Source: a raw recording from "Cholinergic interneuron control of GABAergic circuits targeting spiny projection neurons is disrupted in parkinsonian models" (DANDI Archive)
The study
The authors compare striatal circuits in brain slices from control and Parkinson's-model mice, asking how acetylcholine from cholinergic interneurons acts on GABAergic interneurons that regulate spiny projection neurons.

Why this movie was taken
It is one of many repeated trials, collected to compare electrically evoked acetylcholine release between groups; it was not picked for what it shows. Parkinson's-model mouse 1 (male C57BL/6; keyword "dopamine depletion", exact model not given), slice 4, field 1, trial 3; 280 µm sagittal slice, live. Two-photon imaging of GRAB-ACh3.0, a membrane sensor that brightens when it binds extracellular acetylcholine. Any drug in this trial is not stated. Left: fluorescence, fixed contrast. Right: dF/F against the 3 s before the pulse, from -20% (black) to +150% (white), the same scale in every clip. The field is a disc 50 µm across (0.13 µm pixels, enlarged 3x); black corners and central dot are unscanned. 236 frames, 0 to 12.07 s, about 0.05 s apart. One electrical pulse is logged at 4.95 s, from a bipolar electrode outside the field. Smoothing over 3 frames slightly blurs timing; spatial smoothing hides fine detail, more so on the right. Fine flicker is photon noise. Motion and bleaching are not corrected.

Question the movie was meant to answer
Does the acetylcholine signal change around a single electrical pulse in this field, and if so when, where and for how long?

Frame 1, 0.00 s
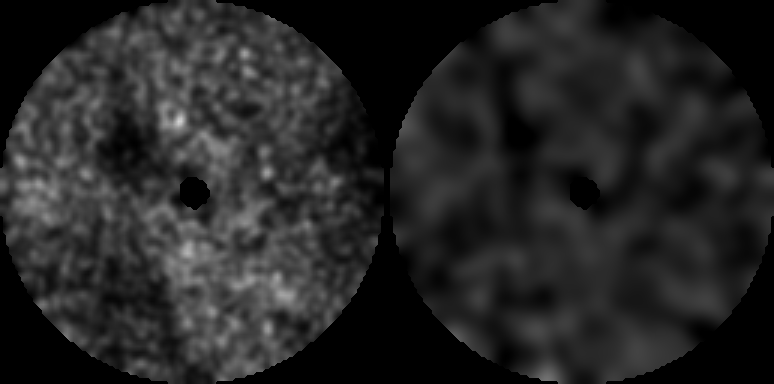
Striatal neuropil at rest fills this 50 µm field, a dense weave of dendrites and axons with GRAB-ACh3.0 on the outer membranes of the expressing cells. The sensor's fluorescence is dim and spread through the mesh, and the darker patches, one beside the centre and a broader one below it, are probably cell bodies or fibre bundles with little sensor membrane.

From other work, cholinergic interneurons are a small percentage of striatal neurons, but their highly branched axons supply most of the local acetylcholine. They fire spontaneously, even in slices, and acetylcholinesterase quickly breaks down what they release. Acetylcholine excites several GABAergic interneurons through nicotinic receptors, and these in turn inhibit spiny projection neurons. Losing dopamine removes D2-receptor restraint on the cholinergic cells, which may alter release in this Parkinson's-model slice.

The pulse at 4.95 s should fire cholinergic axons more or less together, and the sensor will report whether acetylcholine rises here. For now dF/F sits near zero everywhere, with shallow mottling that is mostly photon noise, so no release event stands out. Zero means no departure from this slice's own baseline; tonic acetylcholine could already occupy some sensor without showing.

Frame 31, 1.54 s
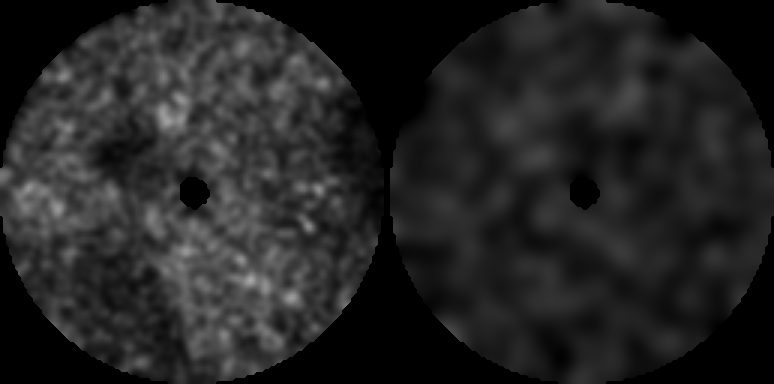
Acetylcholine over this neuropil shows no release event through the first second and a half. GRAB-ACh3.0 does not stay perfectly level: the field average eases from about +4% to +1.5% dF/F, a smooth, field-wide sag that fits mild bleaching of the sensor better than falling acetylcholine. The faint patches that brighten, such as one in the lower left quarter at about 0.26 s, are gone at the next look and match the photon noise elsewhere, so I would not call any of them release.

That does not mean the cholinergic axons are silent. Interneurons firing out of step, with acetylcholinesterase clearing each small release, would probably give a near-constant level that this measure cannot see; silent axons would look the same. No field-wide spontaneous transient appears here.

The dark patches and the small bright spot just above the centre keep their places, so they are real tissue structure and the slice is not drifting. Because the dF/F reference comes from later, 1.95 to 4.95 s, bleaching makes these early values read slightly high.

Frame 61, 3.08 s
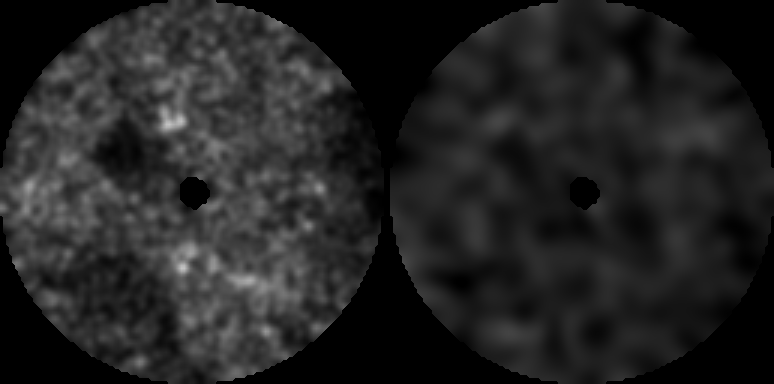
Acetylcholine stays level over this neuropil, with no release event standing out as the pulse approaches. GRAB-ACh3.0 brightens briefly near the upper right rim at 1.80 s and at the right side at 2.05 s, but each patch lasts only about 0.1 to 0.15 s, roughly what one or two noisy raw frames would give after the three-frame averaging, and similar faint ones come and go elsewhere. Photon noise explains them best, although a very small local release could look the same.

Any cholinergic interneurons feeding this patch are therefore not producing a detectable shared burst; firing out of step or staying quiet remain equally possible. Since 1.95 s the tissue has been inside its own reference window, so a near-zero average is partly built in, and only brief departures from it would be informative. The sensor-poor dark patches hold their positions, so the same tissue remains in view.

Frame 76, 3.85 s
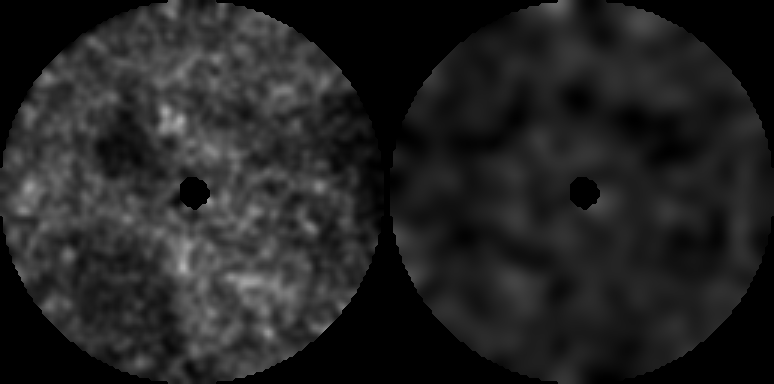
Acetylcholine over this neuropil still shows no detectable change, about a second before the pulse. GRAB-ACh3.0 flickers around its baseline without any patch growing, spreading or fading in sequence. A small brightening at the top rim shows at 3.18 s and again, stronger, at 3.85 s, with a fall to or below baseline between them. The rim is where little tissue is averaged, and the swings go about as far below baseline as above it, so noise is a likelier cause than a repeatedly active release site.

The steady level sets a useful limit: if cholinergic interneurons are firing spontaneously here, their combined output does not rise and fall enough to show above this noise. A single varicosity releasing briefly could still be missed, since its acetylcholine would probably be confined to a small volume and averaged away. A broad, lasting rise after the pulse would therefore stand apart from anything seen so far.

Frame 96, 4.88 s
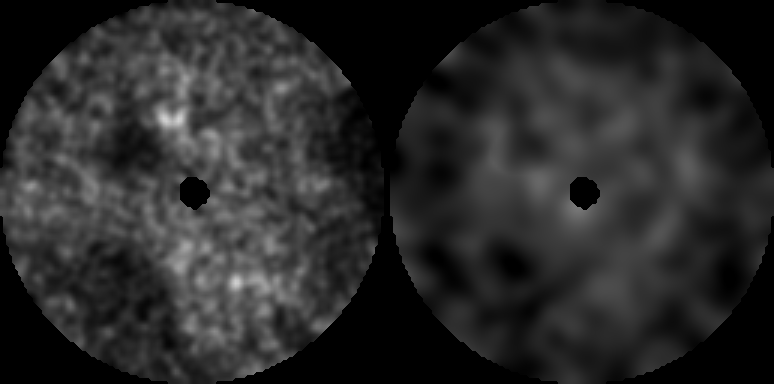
Acetylcholine over this neuropil stays level until at least 4.83 s, then GRAB-ACh3.0 brightens together across the central field at 4.88 s, by roughly +20% around the centre, while the outer tissue stays at baseline. This is broader than any earlier flicker, and a rise shared by the whole central field cannot come from tissue movement alone.

The label falls just before the pulse at 4.95 s, but each image averages neighbouring frames, and the next one spans the pulse. I therefore read this as the leading edge of evoked release: the shock fires cholinergic axons, calcium enters their varicosities, and acetylcholine reaches the sensor within milliseconds. Other fields stimulated at the same logged time also begin to brighten in this image, so a chance spontaneous burst is unlikely.

The central pattern need not mark a release hotspot. The unscanned central dot suggests a spiral scan, and if it runs inward, the centre would be sampled last and show the rise first. Other fields show the same central lead, which supports this. If release is broad, the rim should soon brighten too, and the signal should persist.

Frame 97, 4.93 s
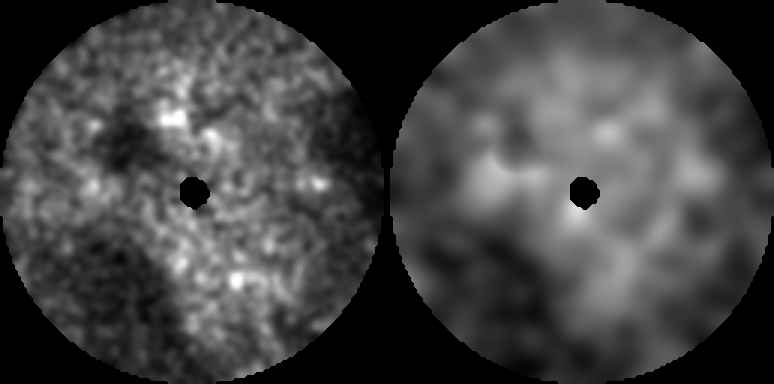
Acetylcholine is now rising across most of this neuropil, as expected if the shock has fired many cholinergic axons together. GRAB-ACh3.0 climbs from about +20% at 4.88 s to roughly +60 to +70% over the central field, and the outer tissue is now lifting too, to about +25%. That supports evoked release, since the three-frame average here reaches past the pulse at 4.95 s.

Diffusion from one site would probably need hundreds of milliseconds to cross this field, and acetylcholinesterase would cut it down on the way, so many varicosities releasing at once is likelier. The weaker rim mostly reflects scan order.

The slice also shifts by about 0.4 µm toward its upper rim with the shock. That is far too small to make a field-wide rise, but it falsifies dF/F at borders: sensor-rich tissue moves onto the lower edge of the small dark patch, brightening it, and the broad lower-left patch encroaches on the tissue above it.

The broad lower-left patch has barely risen and the small dark patch rises less than its surroundings. Both fit cell bodies or fibre bundles with little sensor, so they need not lack acetylcholine. The spot bordering the small dark patch is therefore suspect; the one just below the centre could be a real local difference or noise.

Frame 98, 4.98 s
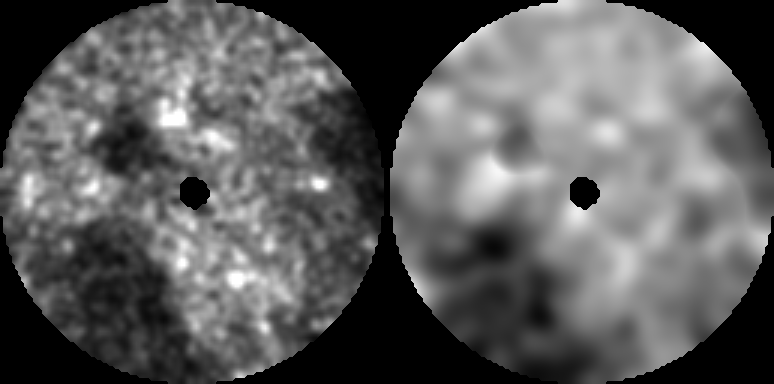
Acetylcholine has now risen across nearly all of the sensor-bearing neuropil, so the release is broad. The outer zone has largely caught up: GRAB-ACh3.0 climbs there from about +25% on average to about +70%, while the centre gains less, from about +70% to +85%. That supports scan order plus frame averaging, not a central hotspot, as the reason the centre led. Near-simultaneous release from many varicosities still fits better than diffusion from one source.

The outer response is uneven. The upper tissue reaches about +90%, the lower outer tissue only about +55 to +60%, although it is no dimmer at rest, so release, clearance or sensor responsiveness may differ over tens of micrometres.

The broad lower-left patch lifts only to about +15%, and its upper border dips below baseline, where the shifted slice has carried dark tissue over brighter tissue. The core of the small dark patch also rises less than its surroundings. Fibre bundles or cell bodies remain likely.

The spot bordering the small dark patch strengthens to perhaps +130 to +140%, but the slice shift inflates it; a neighbour farther from the border reaches about +115% without that excuse. Neighbouring images share raw frames, so this only modestly favours real local differences.

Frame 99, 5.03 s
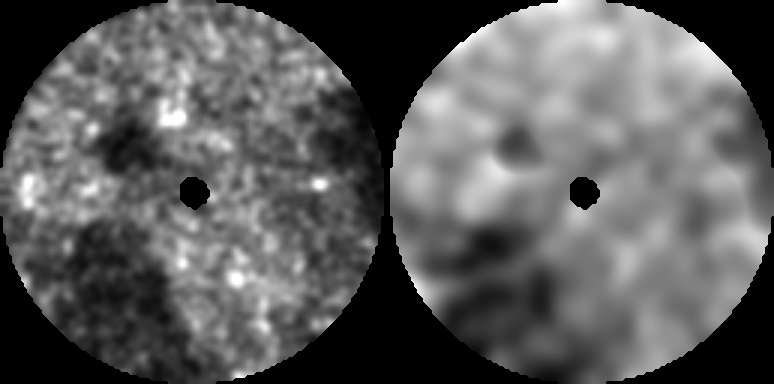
The acetylcholine response is now at its peak across this neuropil, and release itself has probably ended. One shock should trigger exocytosis for only milliseconds, and no second wave of brightening appears. GRAB-ACh3.0 slips in the central tissue, from about +85% to +70%, while the outer zones still climb slightly, the upper tissue to about +95 to +100% and the lower only to about +60%.

The centre rose first and now eases first, which again fits scan order plus frame averaging. A drop over 0.05 s could mark the first effect of acetylcholine being cleared and the sensor letting go, but it needs to continue before I call it decay.

The spots beside the small dark patch and below the centre fade together with the central tissue but still stand above it, so they are not simply one noisy frame. The slice, displaced by about 0.5 µm, accounts for part of the one bordering the dark patch. What is left could be denser release or more responsive sensor. The sensor-poor lower-left patch responds least, at about +20%, as expected for a cell body or fibre bundle.

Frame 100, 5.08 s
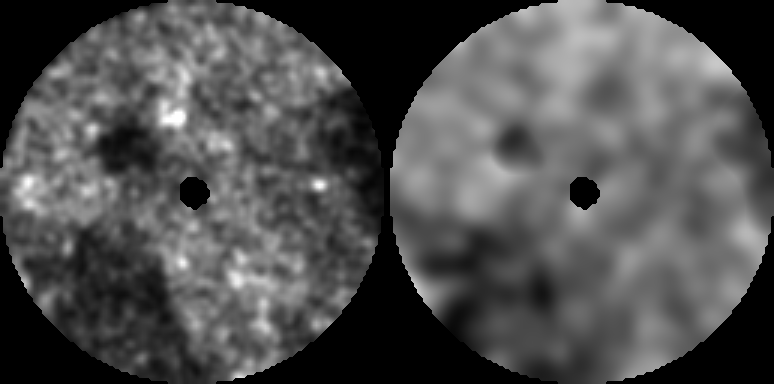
Acetylcholine is now being cleared across this neuropil faster than it is supplied, so the slight central easing at 5.03 s was probably the start of decay. GRAB-ACh3.0 drops together over almost all the sensor-bearing tissue, from about +70% to +55% around the centre, from about +97% to +74% in the upper outer zone and from about +58% to +45% in the lower one. The slow sag before the pulse was only about 1% per second, so bleaching cannot explain a drop this fast.

Acetylcholinesterase probably hydrolyses the transmitter while the rest dilutes by diffusion. In other striatal slices, a drug that inhibits this enzyme prolonged single-pulse GRAB-ACh3.0 signals without changing their peak [PMC13449880], and a striatal model gives diffusion the larger part close to release sites [PMC8878708]. The sensor must also release its bound acetylcholine, so free acetylcholine has probably fallen further than the signal shows. The outer zone, which was still holding or climbing, now falls too, giving no sign of a wave spreading outward.

A dimmer patch above and right of the centre deepens, but it was faintly present before and could be noise. Much of the tissue remains well above baseline, so the response is far from over.

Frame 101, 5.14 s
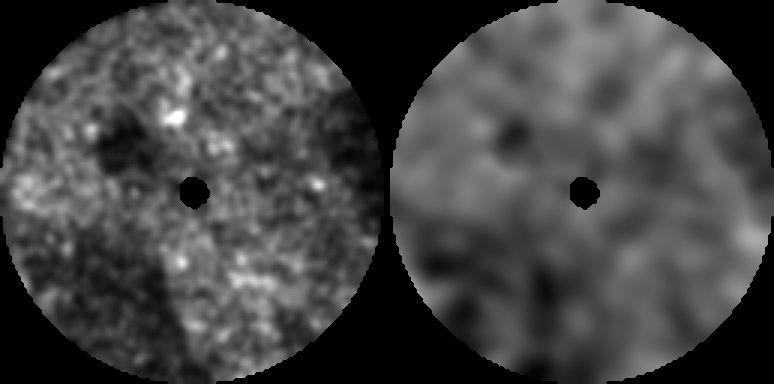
Acetylcholine keeps clearing across this neuropil, with no sign of renewed release. GRAB-ACh3.0 falls from about +55% to +40% around the centre and from about +75% to +55% in the upper outer tissue. Much of the central tissue is thus near half its peak within about 0.15 s. The sensor-poor lower-left patch, which rose only to about +20%, has hardly begun to fade; so few photons come from it that its timing is not reliable.

A fall this broad fits acetylcholinesterase and diffusion working throughout the tissue, with sensor unbinding probably setting part of the visible pace. Whatever its off-rate, the sensor here can lose a quarter of its response in about 0.05 s. Any GABAergic interneurons nearby would have received a brief nicotinic pulse, though their response is not imaged.

The dim patch above and right of the centre persists and another deepens right of centre; local clearance or sensor differences are possible, but shared frames and noise leave this open.

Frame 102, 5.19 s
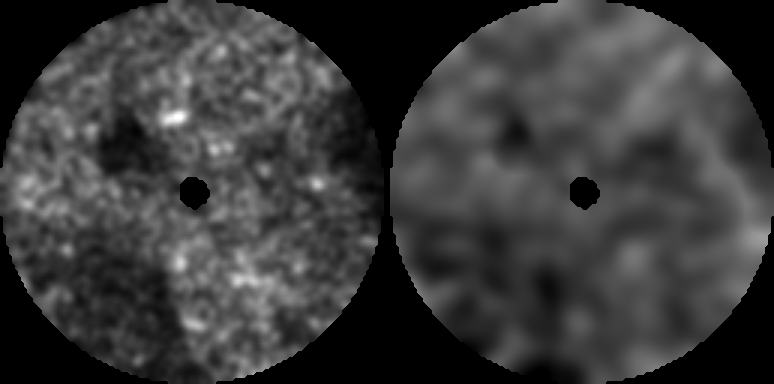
Acetylcholine is still being cleared across this neuropil, and the response is well past half-decay. GRAB-ACh3.0 falls from very roughly +40% to +30% around the centre and from about +60% to +40% along the upper and left tissue. Both zones have lost roughly a quarter to a third of their remaining signal, so the outer zone, which stood higher, drops more in absolute terms. Such proportional loss fits clearance and sensor unbinding acting everywhere, rather than transmitter draining toward one edge.

The dim patch above and right of the centre now largely blends into its surroundings, so noise is its likeliest explanation. The one right of centre remains. A narrow strip along the right side stays brighter, beside sensor-poor tissue. Lingering acetylcholine or slower local clearance is possible, but few photons and shared frames could also produce it.

Most sensor-bearing tissue remains above baseline, and no fresh release appears.

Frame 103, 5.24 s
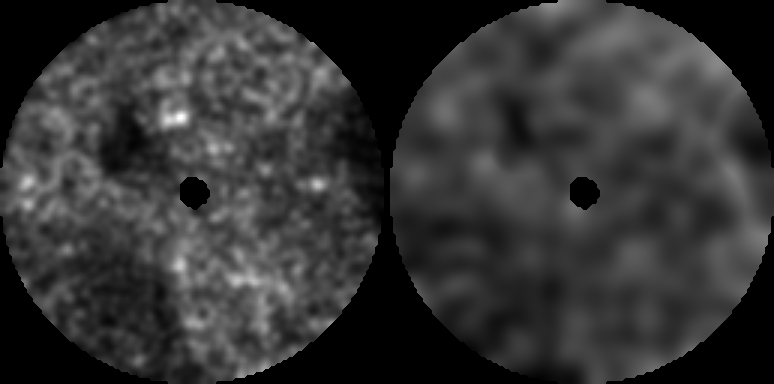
Acetylcholine clearance continues across this neuropil, and about 0.3 s after the pulse the response is down to a low tail. GRAB-ACh3.0 eases from about +28% to +20% around the centre and from about +40% to +31% in the upper outer tissue, so the two zones are converging. The steps are getting smaller, as expected of a roughly exponential decay: most of the free transmitter has probably gone and the sensor is now mainly unbinding, though a small residue of acetylcholine would look similar.

The diagonal bright band in the upper right tissue breaks into separate patches, so it was probably noise rather than a lingering pool. The strip along the right side outlasts it, though thinner. The slice is still displaced by about 0.4 µm from where it lay before the shock, and the strip borders sensor-poor tissue, so part of its excess is a false rise at that edge. The rest could be slower local clearance or noise from few photons.

No new release appears, and most sensor-bearing tissue has not yet reached baseline.

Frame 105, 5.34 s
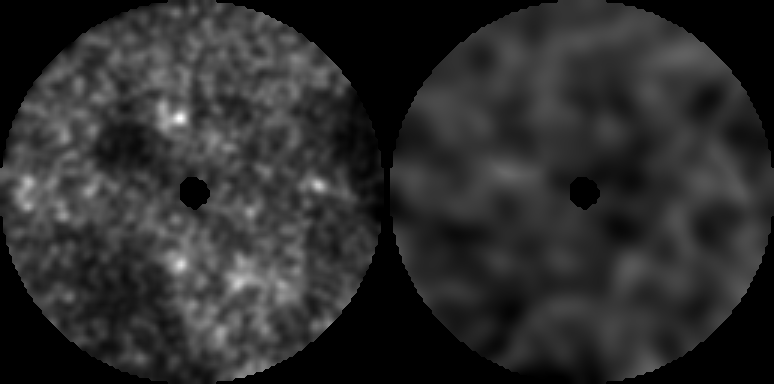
Acetylcholine over this neuropil is nearing its pre-pulse level, about 0.4 s after the shock. GRAB-ACh3.0 averages about +13% across the sensor-bearing tissue, down from about +22% at 5.24 s, and small areas right of the centre already touch or dip below baseline. Those dips are within the noise, so they do not show acetylcholine falling under its resting level, as a pause in cholinergic firing might cause.

The evoked transmitter has probably been mostly hydrolysed or diluted, leaving mainly sensor unbinding or a small residue. The upper tissue, at about +19%, keeps only a slight lead over the lower and central tissue at about +12 to +13%, as expected when all zones lose signal in proportion. The small dark patch beside the centre no longer stands out as a weak responder because the shared signal is fading.

The right-side strip is also fading, which weakens the case for a lasting local pool; the still-displaced slice edge beside sensor-poor tissue remains a source of error. No second release appears.

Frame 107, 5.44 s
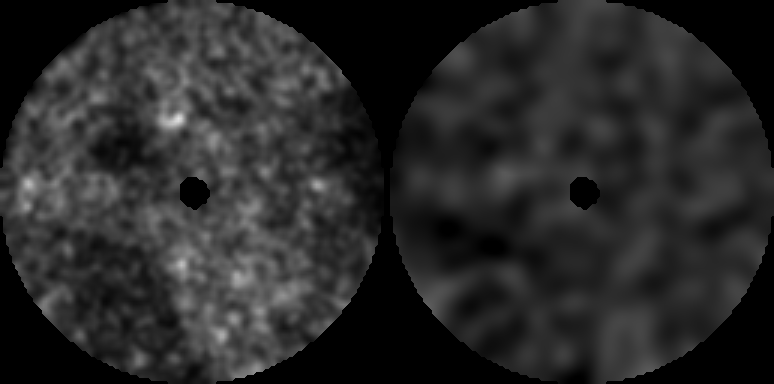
Acetylcholine over this neuropil has settled close to its pre-pulse level about half a second after the shock. GRAB-ACh3.0 slips only a little further, from about +13% to +8% over the sensor-bearing tissue, with patches on either side of baseline. The fast decay is over, and what remains is probably the last sensor unbinding or a trace of transmitter, now hard to separate from noise.

A spot bordering the small dark patch left of the centre brightens at 5.39 s, then fades by 5.44 s. It lies about where a spot stood out during the rise, so a small late release there is possible. However, the slice is still displaced by about 0.35 µm, which carries brighter tissue over that border, and one noisy raw frame would spread across these three averaged images. An edge error plus noise is therefore likelier.

The right-side strip no longer stands out, which argues against a lasting local pool. No broad second release follows.

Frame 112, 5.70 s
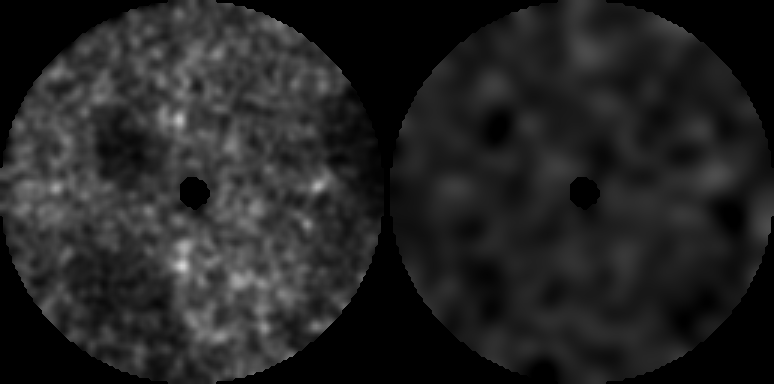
Acetylcholine over this neuropil is back to within a few per cent of its pre-pulse level by roughly 0.75 s after the shock. GRAB-ACh3.0 loses most of the remaining +5 to +10% and now averages about +1%. That is perhaps 2 to 3% above where the slow bleaching alone should have left it, so a faint residue of transmitter or bound sensor may remain. The slice, still displaced by about 0.2 µm, is creeping back more slowly than the signal decayed, so the two are separate events.

From other work, cholinergic interneurons often pause after synchronous activation. D2 receptors promote the pause, loss of those receptors shortens it without abolishing it, and it is missing after long-standing dopamine lesions [PMC12187130]. No field-wide dip below baseline appears here. That does not show that firing continued, because resting acetylcholine may occupy too little sensor for its loss to register.

A small spot just left of the centre brightens at 5.55 s and fades by 5.65 s, but it lies closer to the centre than the 5.39 s spot. This further weakens the case for a repeatedly active late release site. The pit deepening at the small dark patch sits where sensor photons are few, so noise explains it best.

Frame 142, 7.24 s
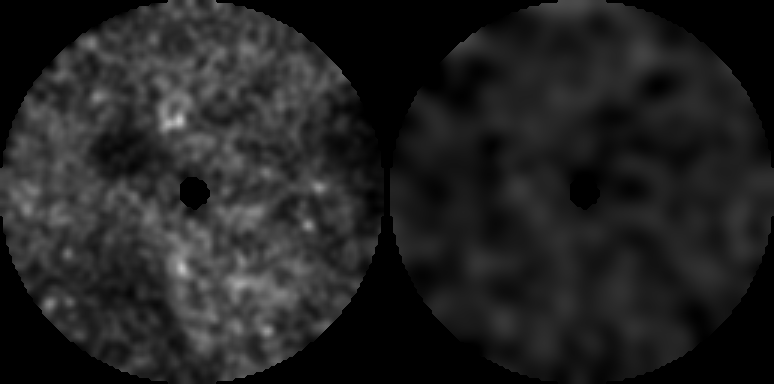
Acetylcholine over this neuropil stays near its pre-pulse level from about 0.75 to 2.3 s after the shock, so the evoked response was a single brief episode. GRAB-ACh3.0 drifts from just above zero dF/F to about -1%, no lower than the slow bleaching seen before the pulse would predict, so there is no sign of reduced tonic acetylcholine.

In other work, cholinergic interneurons can resume firing with a rebound after a pause. No field-wide second rise appears here, so any return to firing was probably too unsynchronised or too weak to register, or those cells did not rebound.

A patch toward the upper right rim brightens modestly from about 6.5 to 6.8 s, then is gone by 6.9 s. It spans several independent raw frames, so a small local release is possible. But it is only slightly stronger than the largest fluctuations before the pulse, one of which lay in the same area, so noise remains likelier. The slice has almost settled back to its original position, and the same tissue is being measured.

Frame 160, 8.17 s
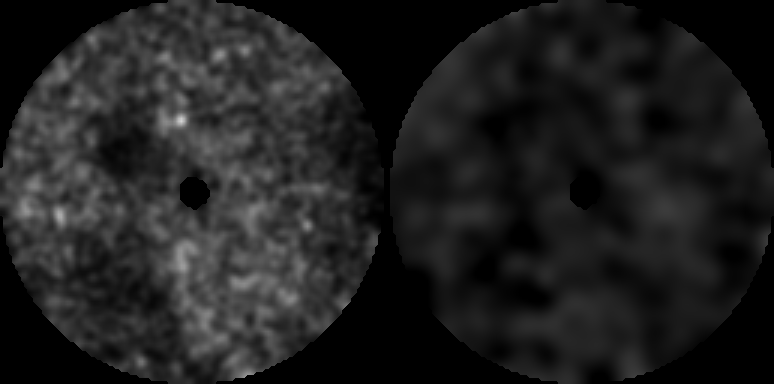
Acetylcholine over this neuropil stays near its pre-pulse level to about 3.2 s after the shock, with no field-wide rebound or late release. GRAB-ACh3.0 sinks slowly from about -1% to -2 to -3% dF/F, a small further decline that follows the bleaching trend from before the pulse and need not mean less acetylcholine. Either steady tonic release or little ongoing release would look like this, so the level alone does not tell us how the cholinergic interneurons are firing.

Between the small dark patch and the centre, a faint spot appears at 7.40 s and again near there at 7.86 and 8.01 s, then is gone by 8.17 s. These images share no raw frames, so a small local release is possible. But the spot is no stronger than flicker elsewhere, and it lies beside sensor-poor tissue, where few photons exaggerate dF/F. Noise remains likelier, and the earlier spots in this area do not settle the question.

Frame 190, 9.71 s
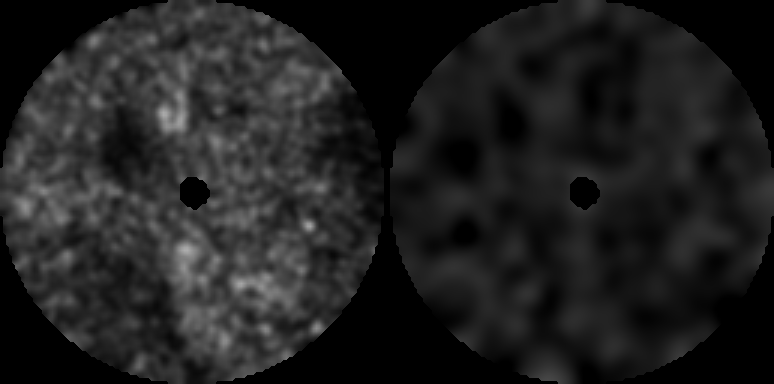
Acetylcholine over this neuropil remains near its pre-pulse level to almost 4.8 s after the shock, with no field-wide rebound or late release. GRAB-ACh3.0 averages about -4% dF/F by now. The decline is smooth and slowing and continues the trend from before the pulse, so mild bleaching explains it without any fall in tonic acetylcholine.

The small dark patch beside the centre reads about +10% at 8.94 s and +15% at 9.19 s, but falls to about -10% between them and is back to baseline by 9.3 s. These are separate flickers of about 0.1 s, not a rise held for half a second. This patch responded less than its surroundings to the evoked release and returns few sensor photons, so noise explains them better than local release. The surrounding sensor-rich neuropil does not brighten with it, which fits that reading.

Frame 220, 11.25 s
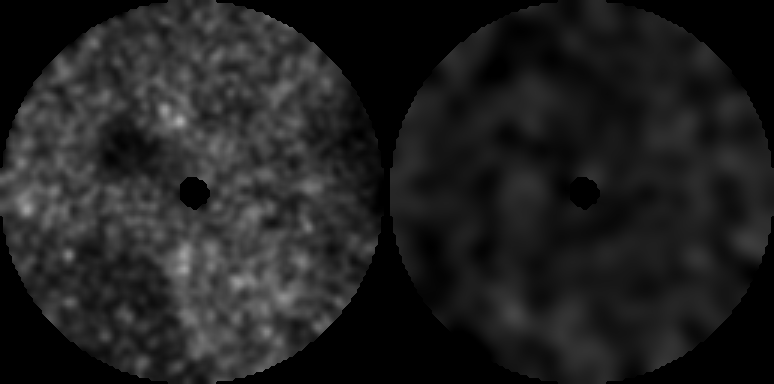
Acetylcholine over this neuropil stays near its pre-pulse level to about 6.3 s after the shock, with no delayed release or field-wide rebound. GRAB-ACh3.0 holds at about -3 to -4.5% dF/F. The deficit no longer deepens clearly and lies on the slowing bleaching trend, so it gives no evidence of lower tonic acetylcholine, although a very small change could hide in it.

A faint streak above and right of the centre at 10.99 s has mostly broken up by 11.25 s and is no stronger than flicker elsewhere, so I would not call it release. The small dark patch shows no sustained rise, as expected if its earlier flickers were noise.

The cholinergic axons here therefore gave one detectable shared release. Any firing since then has probably been too scattered, or its acetylcholine cleared too quickly, to lift the sensor above the noise; silent axons would look the same.

